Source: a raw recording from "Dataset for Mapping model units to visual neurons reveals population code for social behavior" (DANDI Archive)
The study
Lobula columnar (LC) neurons carry visual signals from the fruit fly's optic lobe to the central brain, where the axons of each type converge in one optic glomerulus. The authors ask how LC types encode the sight of a female and guide male courtship, using silencing, a neural network model and calcium imaging.

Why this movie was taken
It is one of many recordings made to measure visual responses of five LC types (LC6, LC11, LC12, LC15, LC17) in the right hemisphere of head-fixed males (4-7 days old) on an air-supported ball. A screen on the fly's right showed moving spots and an animated female changing size, position and rotation. The file does not name the LC type or say which stimulus played when. GCaMP6f in the axon terminals brightens with calcium; single-plane two-photon. Left: fluorescence. Right: smoothed rise above each pixel's 25th percentile in this clip (black 0, white 60 raw units). The clip is a 59.7 s excerpt, 200 frames about 0.3 s apart, each averaging 15 raw frames. Sideways motion was corrected; depth motion and bleaching were not. Speckle is photon noise. Scale not recorded; the picture may be rotated or mirrored.

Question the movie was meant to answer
Does calcium in these terminals change during the visual session, and if so when, where and how strongly?

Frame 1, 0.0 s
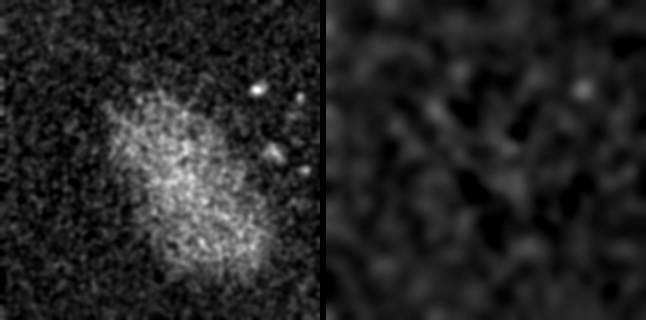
The axon terminals of one LC type fill a single optic glomerulus, the elongated body of GCaMP6f fluorescence here, with a mottled texture that fits many fine, intermingled terminals too small to resolve. Each LC neuron spreads its dendrites over a small patch of the lobula, so it views one part of visual space, and sends its axon to this shared glomerulus in the central brain. From other work, spikes or graded depolarisation arriving at such terminals open voltage-gated calcium channels; the calcium drives transmitter release and also binds GCaMP6f, which brightens within a fraction of a second and fades over roughly a second. Because retinal position is largely lost in most glomeruli, a visual object may raise calcium across much of the terminal field. The experiment asks whether moving spots or an animated female do so in a male.

At present the terminals sit near their resting calcium level. The glomerulus is visible through GCaMP6f's baseline fluorescence, yet the rise map shows only weak, scattered patches, no stronger inside the glomerulus than outside. The few compact bright spots beside it are probably labelled axons or neurites cut by the imaging plane; one is slightly above its own baseline, which alone is not evidence of a response.

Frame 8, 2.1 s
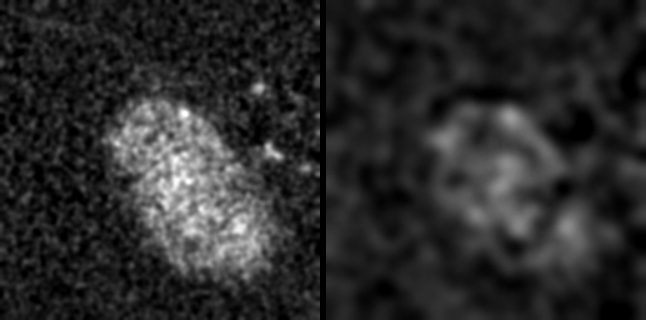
The LC terminals now begin to take up calcium together. After more than a second at rest, GCaMP6f first rises weakly across the glomerulus at 1.8 s, with its strongest patch near one end, and by 2.1 s the rise is clearer and fills most of the terminal field while the surrounding tissue stays dark. A rise this broad over about two frames suggests that many LC axons were depolarised at nearly the same time, opening calcium channels in their terminals; a moving or growing object on the screen could do this, but without stimulus timing spontaneous or movement-related activity is equally possible.

The rise is still moderate and uneven, probably because some axons are more active than others, plus photon noise. The bright rim with a dark band just outside hints at slight tissue movement, which may exaggerate the edge but would not easily explain the gain in the interior. The neurites beside the glomerulus show no matching rise.

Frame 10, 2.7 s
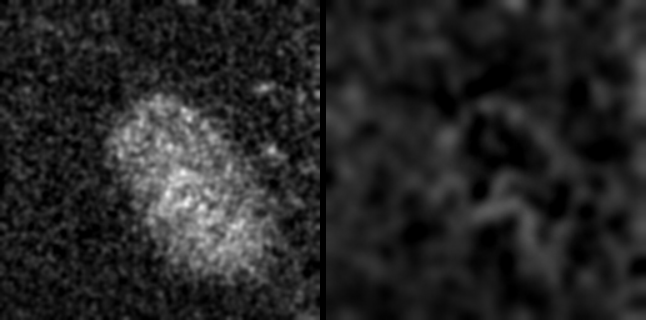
The terminals' brief, moderate GCaMP6f rise is already over: from about 19% above rest at 2.1 s it eases to about 12% and becomes patchy at 2.4 s, and by 2.7 s the glomerulus is back near its baseline apart from a faint bent streak across its middle. The axons probably stopped being driven almost at once, the channels closed, and pumps and buffers cleared the terminals. A fall within about 0.6 s is fast but plausible for GCaMP6f after a small, short calcium entry; sustained drive would have held the signal up.

Movement clouds the end of the event rather than its start. The neurites beside the glomerulus keep their usual brightness while the terminals are raised, at 1.8 to 2.4 s, and dim only at 2.7 s, when the rise has gone, as if the brain then shifted slightly in depth. A shift that comes afterwards cannot have produced the rise, although it may make the last step of the fall look steeper. The event is therefore probably a weak, transient calcium response shared by many axons, with nothing here to say whether sight, behaviour or spontaneous activity drove it.

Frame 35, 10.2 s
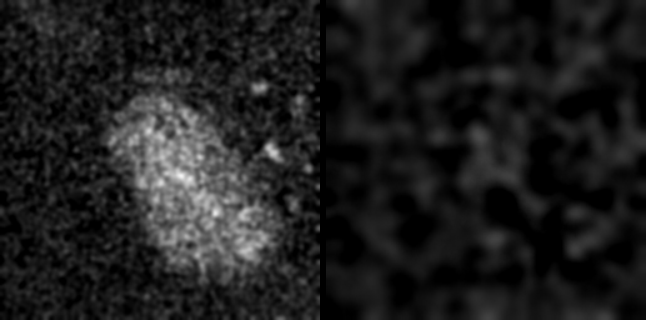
The LC terminals stay at rest for these seven and a half seconds. The faint bent streak left in the glomerulus at 2.7 s is gone by 3.9 s, and the weak GCaMP6f patches that follow change place each time, are hardly stronger inside the glomerulus than outside, and never join into a shared rise, as expected from photon noise. Averaged over the glomerulus and measured against the surrounding tissue, fluorescence varies by only about 2%, so even a brief shared response of the size seen at 2.1 s would have stood out. Calcium pumping and buffering therefore probably match the small resting leak, with too little axonal drive to register. The screen may have been blank, or showing something this LC type ignores; the recording cannot separate these.

The neurites beside the glomerulus stay dim at 3.0 s and are back by 3.3 s. Such a quick return fits tissue slipping briefly out of the imaging plane. Because the slip began only as the earlier rise ended, it does not explain that rise, which remains a probable small calcium response.

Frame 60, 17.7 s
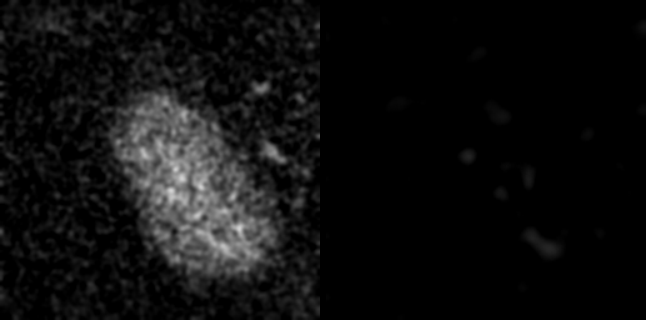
The LC terminals remain at rest for another seven and a half seconds, with no lasting calcium entry shared across the glomerulus. Small GCaMP6f patches come and go in different places, including a forked streak toward one end at 15.3 s that has faded by 16.5 s. The largest lift, about 7% of resting fluorescence at 14.1 s, lasts a single moment, too little to say that the axons fired.

From about 16.5 s the light reaching the detector from unlabelled tissue sinks, until at 17.7 s the rise map is almost black inside and outside the glomerulus alike. Calcium clearance would dim the labelled terminals rather than unlabelled tissue, so this is probably less stray light, perhaps because something dark grew on the screen. Measured against the surrounding tissue the terminals do not change, so the dimming hides no shared response: if it was a visual event, this LC type did not answer it detectably.

The neurites beside the glomerulus dim together at 12.6 s and recover by 13.8 s without any broad terminal rise. If that was a depth shift, such shifts do not mimic a response, which weakens movement as an explanation for the 2.1 s event.

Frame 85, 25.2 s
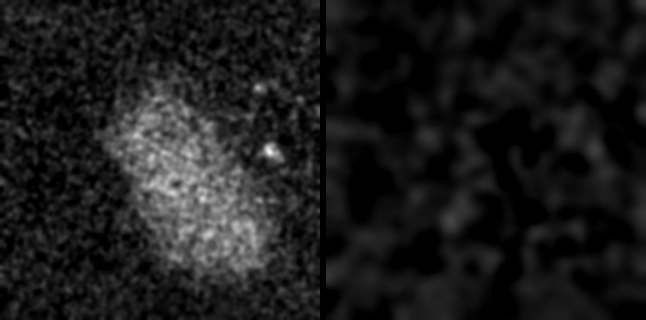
The LC terminals stay at rest through this interval, with no calcium entry shared across the glomerulus. The strongest candidate is a curved GCaMP6f patch in the middle of the terminal field at 20.1 s, with weaker signal near the same place at 21.6 s. It could be slight activity in a few axons, but it changes shape, is barely above the flicker and has no counterpart there by 25.2 s, so noise explains it as well.

The background darkening that began before 17.7 s deepens to 18.0 s and then ends abruptly at 18.3 s, and a shallower one covers about 21.0 to 22.8 s. Both reach unlabelled tissue as much as terminals, as does the faint lift at 18.9, 24.0 and 25.2 s. A slow fall with a sudden return looks more like a changing screen than like detector drift, and certainly not like calcium clearance.

Measured against the surrounding tissue, the terminals neither rise nor fall through these swings. At 25.2 s, when much of the interior looks dark in the rise map, the glomerulus as a whole is only about 2% below its usual fluorescence, within the flicker, so neither calcium loss nor bleaching needs to be invoked.

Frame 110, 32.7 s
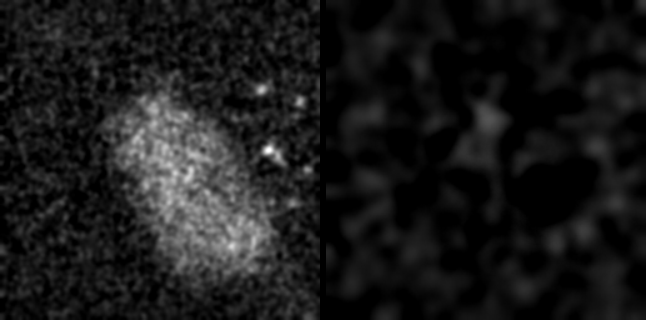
The LC terminals show a weak, brief GCaMP6f rise spread over much of the glomerulus. It emerges at about 28.2 s, holds near 10% above rest at 28.5 and 28.8 s, strongest in the middle and with a second patch near one end, and is within the flicker by 29.4 s. Modest depolarisation of many axons, or firing in a few, would let in this much calcium.

The rise is easy to overlook because the background darkens over the same second, turning unlabelled tissue almost black in the rise map at 28.8 s and pulling the glomerulus down with it; only against the surrounding tissue does the gain appear. The darkening does not create it, since a deeper one at 18.0 s left the terminals unchanged. If the darkening is the screen, with something dark growing on it, this would be a visual response, but that is a guess, and the earlier darkening drew none.

Two patches at 26.4 s and one toward an end at 32.7 s lie elsewhere and are little above noise. The neurites fade at 31.5 s and recover by 32.7 s without a broad terminal rise. As at 12.6 s, a brief depth shift, if that is the cause, does not mimic a response.

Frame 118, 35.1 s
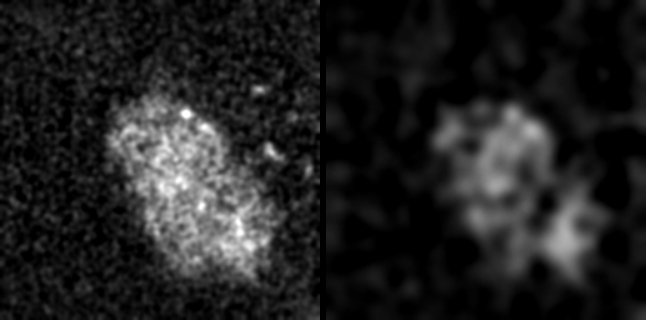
The LC terminals now probably take up calcium across much of the glomerulus, the best-supported response so far. They are still at rest at 34.5 s. By 34.8 s GCaMP6f has risen about 14% on average, in the middle of the glomerulus, toward one end and at a compact point on its rim, while the flank near the other end has not yet changed. By 35.1 s the average rise is nearly 30% and reaches most of the terminal field, with unlabelled tissue still dark, which rules out stray light.

Many axons were probably depolarised within less than a second, opening calcium channels and promoting transmitter release. The rise is uneven, and the compact bright points, the rim point above all, are probably the more active terminals or clusters of them. The early sites need not be a retinal map: other LC glomeruli mostly lack one (PMC5293491). A moving spot or female could be the drive, but so could spontaneous or behaviour-linked activity.

Movement explains this poorly. The neurites beside the glomerulus keep close to their usual brightness at both moments, and no stretch of its edge falls below its resting level, so the notched look comes from unequal activity between neighbouring patches.

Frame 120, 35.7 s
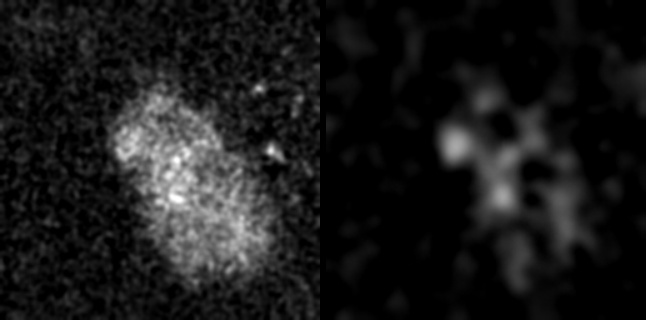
The LC terminals' calcium response now shifts place as its total shrinks. Averaged over the glomerulus the GCaMP6f rise eases from nearly 30% at 35.1 s to about 24% at 35.4 s and 19% at 35.7 s, so much of the field is still raised and drive has not ended.

The decline is in the terminals that led: the rim point and the end beside which the response began lose well over half their gain. Over the same 0.6 s the flank near the opposite end climbs steadily, from about 20% to about 70% above its resting level, and the middle also gains. In those terminals calcium entry must still outpace pumping and buffering, so transmitter release is probably falling in one group of axons while it grows in another. Both sites keep roughly the same positions, which noise rarely does.

Calcium does not pass between separate axons over this distance, so the drive itself has probably moved from one set of axons to another. An object crossing neighbouring receptive fields would do this, as would staggered spontaneous firing. The nearest neurite stays close to its usual brightness, so a depth shift that swaps one set of terminals for another is less likely.

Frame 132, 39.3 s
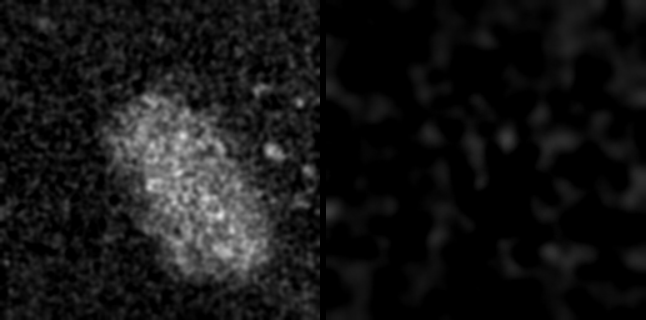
The LC terminals surge again before they have recovered, then return to rest. By 36.0 s GCaMP6f is back to about 30% above rest, with the flank roughly doubled and the middle up by about three quarters, both at the top of the map's range in places. At 36.6 s the average peaks at about 33%, but the flank and middle have eased while the rim point and the opposite end have risen again. The neighbouring neurites stay visible and unlabelled tissue stays dark, which argues against a depth shift or stray light.

Renewed depolarisation probably reopened calcium channels, first in the flank and central axons and then in the group that led at 34.8 s. The flank is no brighter than its surroundings at rest and the centre only slightly so, so denser terminals explain these sites poorly; stronger drive to particular axons is likelier. An object passing to and fro, or bursts of spontaneous activity, would both fit.

The signal drops by more than half by 36.9 s and is within the flicker by 37.5 s, so the whole episode lasted nearly two and a half seconds. The terminals then stay at rest through 39.3 s; the faint lift at 38.1 s also covers unlabelled tissue.

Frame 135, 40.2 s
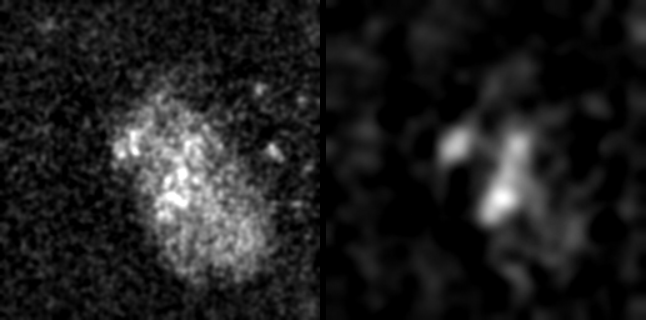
A subset of LC axons now probably drives strong, local calcium entry, the third surge in about six seconds and more focal at its onset than the first. The terminals are at rest through 39.6 s, and at 39.9 s there is only a faint lift, slightly stronger on the flank and in the middle. By 40.2 s GCaMP6f has jumped by about 80% of its resting level in a compact patch on the flank near one end and by about 60% in an elongated band through the middle, while the opposite end rises only weakly and the rim point hardly at all. Calcium channels in those terminals have probably opened within about 0.3 s, which should raise transmitter release there.

The sites are those that gained at 35.7 s and were strongest at 36.0 s, which supports repeated drive to the same axons, or to terminals that respond most readily. The neurites stay visible and the edge of the glomerulus beside the patch stays at its resting level; its indented look comes from the bright patch next to it, so there is no sign of tissue movement here. An object returning to the same part of the visual field would fit, as would recurrent spontaneous bursts.

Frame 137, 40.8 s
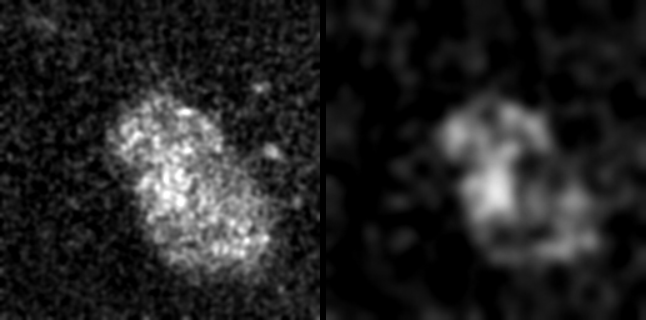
The calcium response peaks among the central terminals and then involves more of the glomerulus. GCaMP6f in the central band is strongest at 40.5 s, at the top of the map's range, while the flank patch persists and weaker rises appear toward both ends. By 40.8 s the centre has begun to ease overall but remains among the strongest sites, the flank is lower, and the end opposite the flank has strengthened. The rim point, which had barely changed, has about doubled. The average over the glomerulus holds at about 32%.

Calcium does not diffuse between separate axons over this distance, so additional axons were probably depolarised slightly later, or were driven more weakly and took longer to rise above the noise. The first could happen as an object moves or grows across neighbouring receptive fields. Here the flank and centre lead and the rim point follows, the reverse of 34.8 s, so the two groups can be recruited in either order.

At 40.8 s the rise seems to follow the glomerulus's edge, but the neurites keep about their usual brightness and no part of the edge falls below its resting level. The rim terminals are therefore probably active rather than displaced.

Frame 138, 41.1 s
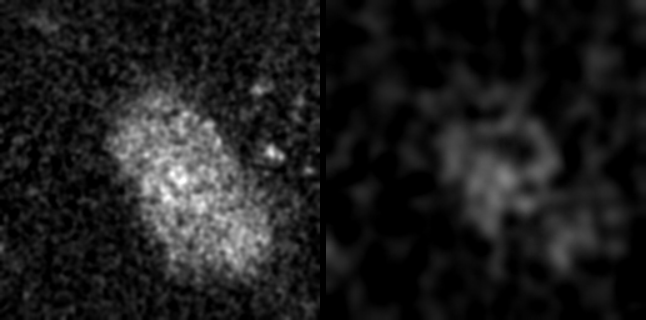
The LC terminals are now losing calcium across the whole glomerulus. Within about 0.3 s the GCaMP6f rise falls by about half on average, from 32% to 16% above rest, in the central band and in the clumps toward both ends alike, leaving a broken remnant that is still strongest in the middle. Drive to most axons has probably weakened or stopped, so pumps and buffers now outpace calcium entry and transmitter release should be falling.

Central and peripheral terminals drop by a broadly similar proportion, so the lasting central signal may simply reflect its higher peak rather than longer firing. The axons recruited last, including those at the rim point, also fade at once, which suggests that their drive was brief.

The neurites beside the glomerulus are clear, as they were at 40.8 s, so loss of focus explains this decline poorly. A similar drop at 35.7 s was followed by renewed activity, so the episode may not be over.

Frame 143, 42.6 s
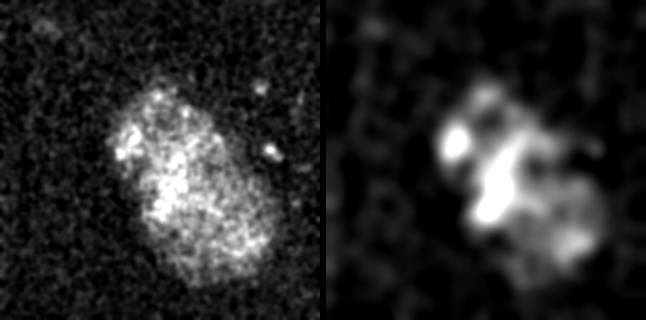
The LC terminals first clear nearly all their calcium, then take up more in the strongest response so far. GCaMP6f falls to about 6% above rest by 41.7 s and stays there at 42.0 s, so the next rise reflects new drive rather than calcium left over. By 42.3 s it is about 24% up across much of the glomerulus, with the compact rim point more than doubled and the middle clearly raised. By 42.6 s the average rise is about 50%; the central band and the flank patch reach the top of the map's range, with the flank more than doubled, while both ends rise less.

The same two sites dominate again, which strengthens the case for a particular subset of axons being driven hardest, or having the most excitable terminals. This time the rim point and a broad rise come before the strong focal one, as at 34.8 s and the reverse of 40.2 to 40.8 s, so recruitment has no fixed order. Inputs that vary from pass to pass, or varying spontaneous bursts, would both fit.

The nearest neurite dims at 42.0 and 42.3 s and returns by 42.6 s, but the outer one does not, and no part of the glomerulus's edge falls below its resting level. A shift could not easily double the flank while unlabelled tissue stays dark, so calcium entry is the better reading.

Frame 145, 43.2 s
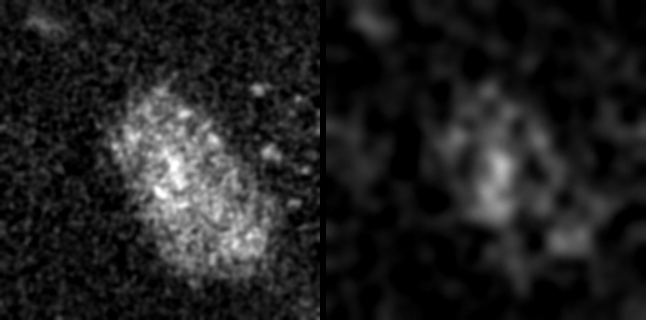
The LC terminals hold their strong calcium response for one more moment, then clear most of it. At 42.9 s the GCaMP6f rise is still nearly 50% on average and at the top of the map's range on the flank and in the middle, with both ends raised, so drive probably lasted at least part of that time. By 43.2 s it has dropped by more than half, to about 20%, as expected if channels close while pumps and buffers remove calcium, and transmitter release should fall with it. Such a loss within 0.3 s means a half-decay of at most about a quarter of a second.

The two dominant sites fall together: the flank keeps about a third of its gain and the central band a little under half. Both are still above the flicker, and the difference between them is no larger than photon noise would give, so the central axons need not have been driven longer, although the centre looks the more conspicuous in the rise map.

The nearest neurite is dimmer at 42.9 s, when the response is still at its height, and about normal at 43.2 s. A depth shift therefore explains the fall poorly, and labelled terminals still visible across the glomerulus argue the same way.

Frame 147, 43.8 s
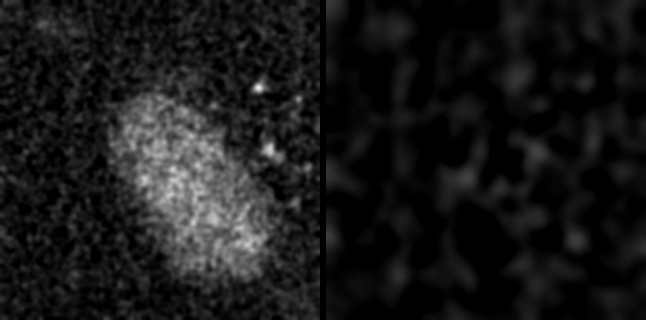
The LC terminals finish clearing their calcium and return to rest. From about 20% above rest at 43.2 s the glomerulus drops to about 7% at 43.5 s, with only a faint central remnant, and by 43.8 s the GCaMP6f rise is no stronger inside the glomerulus than outside. The signal loses more than half of what remains in each 0.3 s step, the smooth course of clearance after drive has stopped. With no plateau in the middle, the central axons were probably not being driven much longer than the flank axons. Calcium channels have presumably closed, and evoked transmitter release has probably stopped.

The neurites are clear at 43.5 and 43.8 s, so loss of focus explains the final decline poorly. The compact bright points within the glomerulus give way to an even mottle, as expected if some marked active terminals.

A small patch near one end keeps its place while fading. A few axons there may clear more slowly, but by 43.8 s it is within the flicker.

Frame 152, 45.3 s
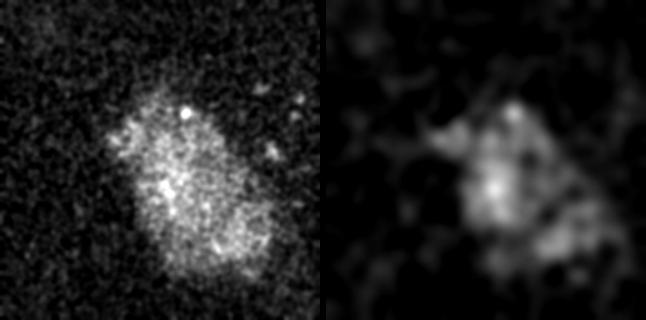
The LC terminals are driven again after about a second at rest, a fifth calcium surge since 34.8 s. Through 44.7 s GCaMP6f shows only flicker. At 45.0 s a weak rise of about 12% appears across the glomerulus, clearest in the middle and at a compact point on the rim, and by 45.3 s it is about 33% on average, large in the central band and moderate on the flank and in clumps toward the opposite end, with unlabelled tissue dark. Calcium entry must therefore be outpacing clearance in many axons, and transmitter release is probably rising.

The central axons are prominent once more, supporting a consistently responsive subset. The rim point more than doubles by 45.3 s. It brightened in the same place at 35.1, 36.6, 40.8 and 42.3 s, each time with a rise across the glomerulus, and is no brighter than its surroundings at rest, so it is probably a small cluster of active terminals rather than a neurite shifted into the plane. As at 34.8 and 42.3 s, it is among the first to respond.

The nearest neurite keeps its brightness and no part of the glomerulus's edge falls below its resting level, so nothing here shows that the tissue moves when these axons fire. Visual and behaviour-linked drive remain equally possible.

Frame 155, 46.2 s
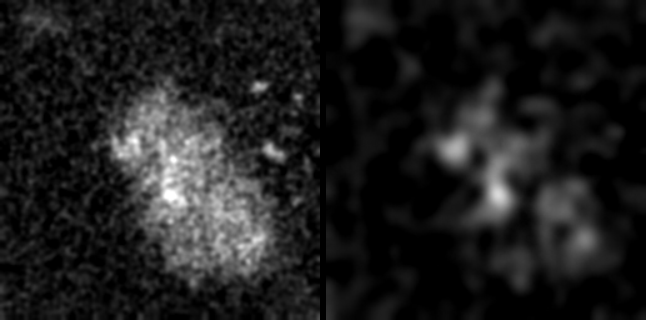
The LC terminals keep responding, but the active group changes instead of the whole field clearing at once. The average GCaMP6f rise goes from 33% at 45.3 s to 26% at 45.6 s, 28% at 45.9 s and 22% at 46.2 s. The middle stays raised throughout, easing slightly at 45.6 s, recovering as an elongated band at 45.9 s and shrinking toward a compact patch by 46.2 s. The flank was no higher than its neighbours at 45.3 s, yet climbs to about 70% above rest at 45.6 s and stays high, so calcium must still be entering there.

The rim point fades over the same frames: from more than doubled at 45.3 s it loses over half by 45.6 s, is weak at 45.9 s and gone by 46.2 s. That is as fast as the whole glomerulus cleared after 42.9 s, so it fits terminals whose drive has stopped. The rim axons therefore lead and the flank axons follow, as between 35.1 and 35.7 s, and transmitter release probably passes from one group to the other.

The neurites stay visible, so a depth shift is an unlikely cause of the exchange. An object crossing neighbouring receptive fields, or staggered spontaneous firing, would fit.

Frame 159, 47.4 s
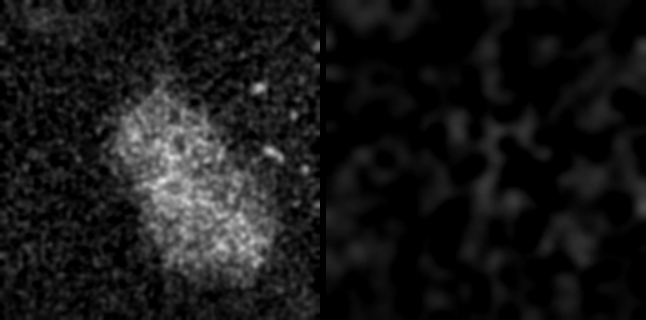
The LC terminals finish their response piecemeal and reach rest by 47.4 s, when GCaMP6f shows only flicker. At 46.5 s the centre drops sharply while the flank patch holds. At 46.8 s the flank fades, yet a compact patch returns at nearly the same central site and the rim point brightens again. By 47.1 s the centre is weak and diffuse, and the brightest point is toward one end, where a patch was already raised at 46.2 s.

Global calcium clearance would dim these sites together, so small groups of axons probably receive brief, unsynchronised late drive, keeping some transmitter release going as most terminals recover. The end and central patches last only one frame each, so noise could create them, but the average over the glomerulus stays 9 to 13% above rest until 47.1 s and the patches return to earlier sites, which favours activity. The neurites stay visible, making a large depth shift unlikely.

From its 45.0 s onset the response lasted a little over two seconds, about as long as the double-peaked one from 34.8 to 37.2 s; the two between were shorter. An object moving across receptive fields or waning spontaneous firing would both fit.

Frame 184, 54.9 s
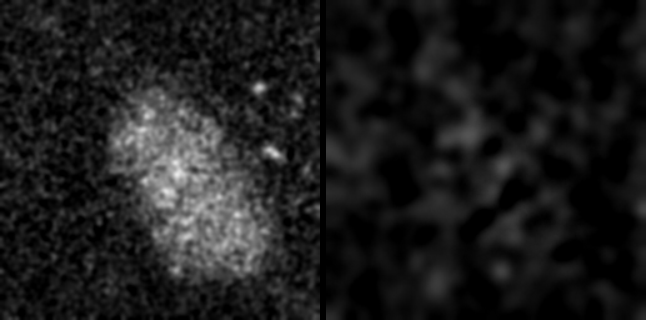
The LC terminals have gone mostly quiet again, and the run of strong responses that began at 34.8 s has ended. No rise approaches those of the preceding twelve seconds, during which the terminals were raised for more than half the time. The drive has therefore probably stopped or become weaker, as it might if the stimulus changed, the fly's behaviour changed or a spontaneous bout ended. In other flies, walking reduces the responses of some of the LC types recorded in this study (PMC9651947), so quiet need not mean an empty screen.

Small responses probably continue. At 49.8 and 50.1 s GCaMP6f is about 7 to 8% above rest over the glomerulus, with weak signal at the same places that dominated earlier, which photon noise would not favour. At 51.0 s the rim point brightens sharply for one frame while the average is again about 8% up; its return to an old site suggests brief activity there, though the rest of the pattern is irregular. A lift of similar size at 53.1 s is less certain. The faint lift at 54.9 s extends outside the glomerulus.

The neurites remain visible and the glomerulus keeps its usual fluorescence, so loss of focus poorly explains the quiet, and any lasting calcium elevation after the repeated responses is no more than a few per cent.

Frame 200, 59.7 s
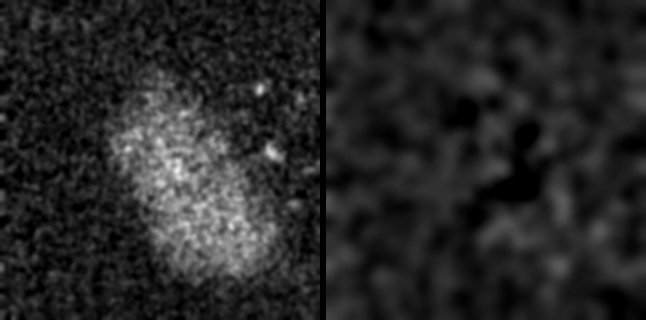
The LC terminals stay close to rest to the end of the clip, apart from one weak response. A small GCaMP6f patch in the middle at 56.4 s is little above noise, but at 57.0 s the glomerulus is about 10% above rest, with the rim point nearly doubled, and at 57.3 s still about 8%, as a looser central cluster while unlabelled tissue is nearly black. These are the places that dominated the earlier responses, so some of the same axons were probably driven slightly. The rise is far weaker than those responses and gone by 57.9 s. The outer neurite dims at 57.3 s, but the rise was already present at 57.0 s, when it was normal, so movement explains the onset poorly.

The lift at 58.8 and 59.7 s covers unlabelled tissue as well, and the terminals do not change relative to it, so it is not calcium entry. Terminal calcium therefore did change during the session, most convincingly in the bursts between 34.8 and 47.1 s, in which a central and flank group and a rim and end group took turns. Without stimulus or behaviour timing their cause remains open.

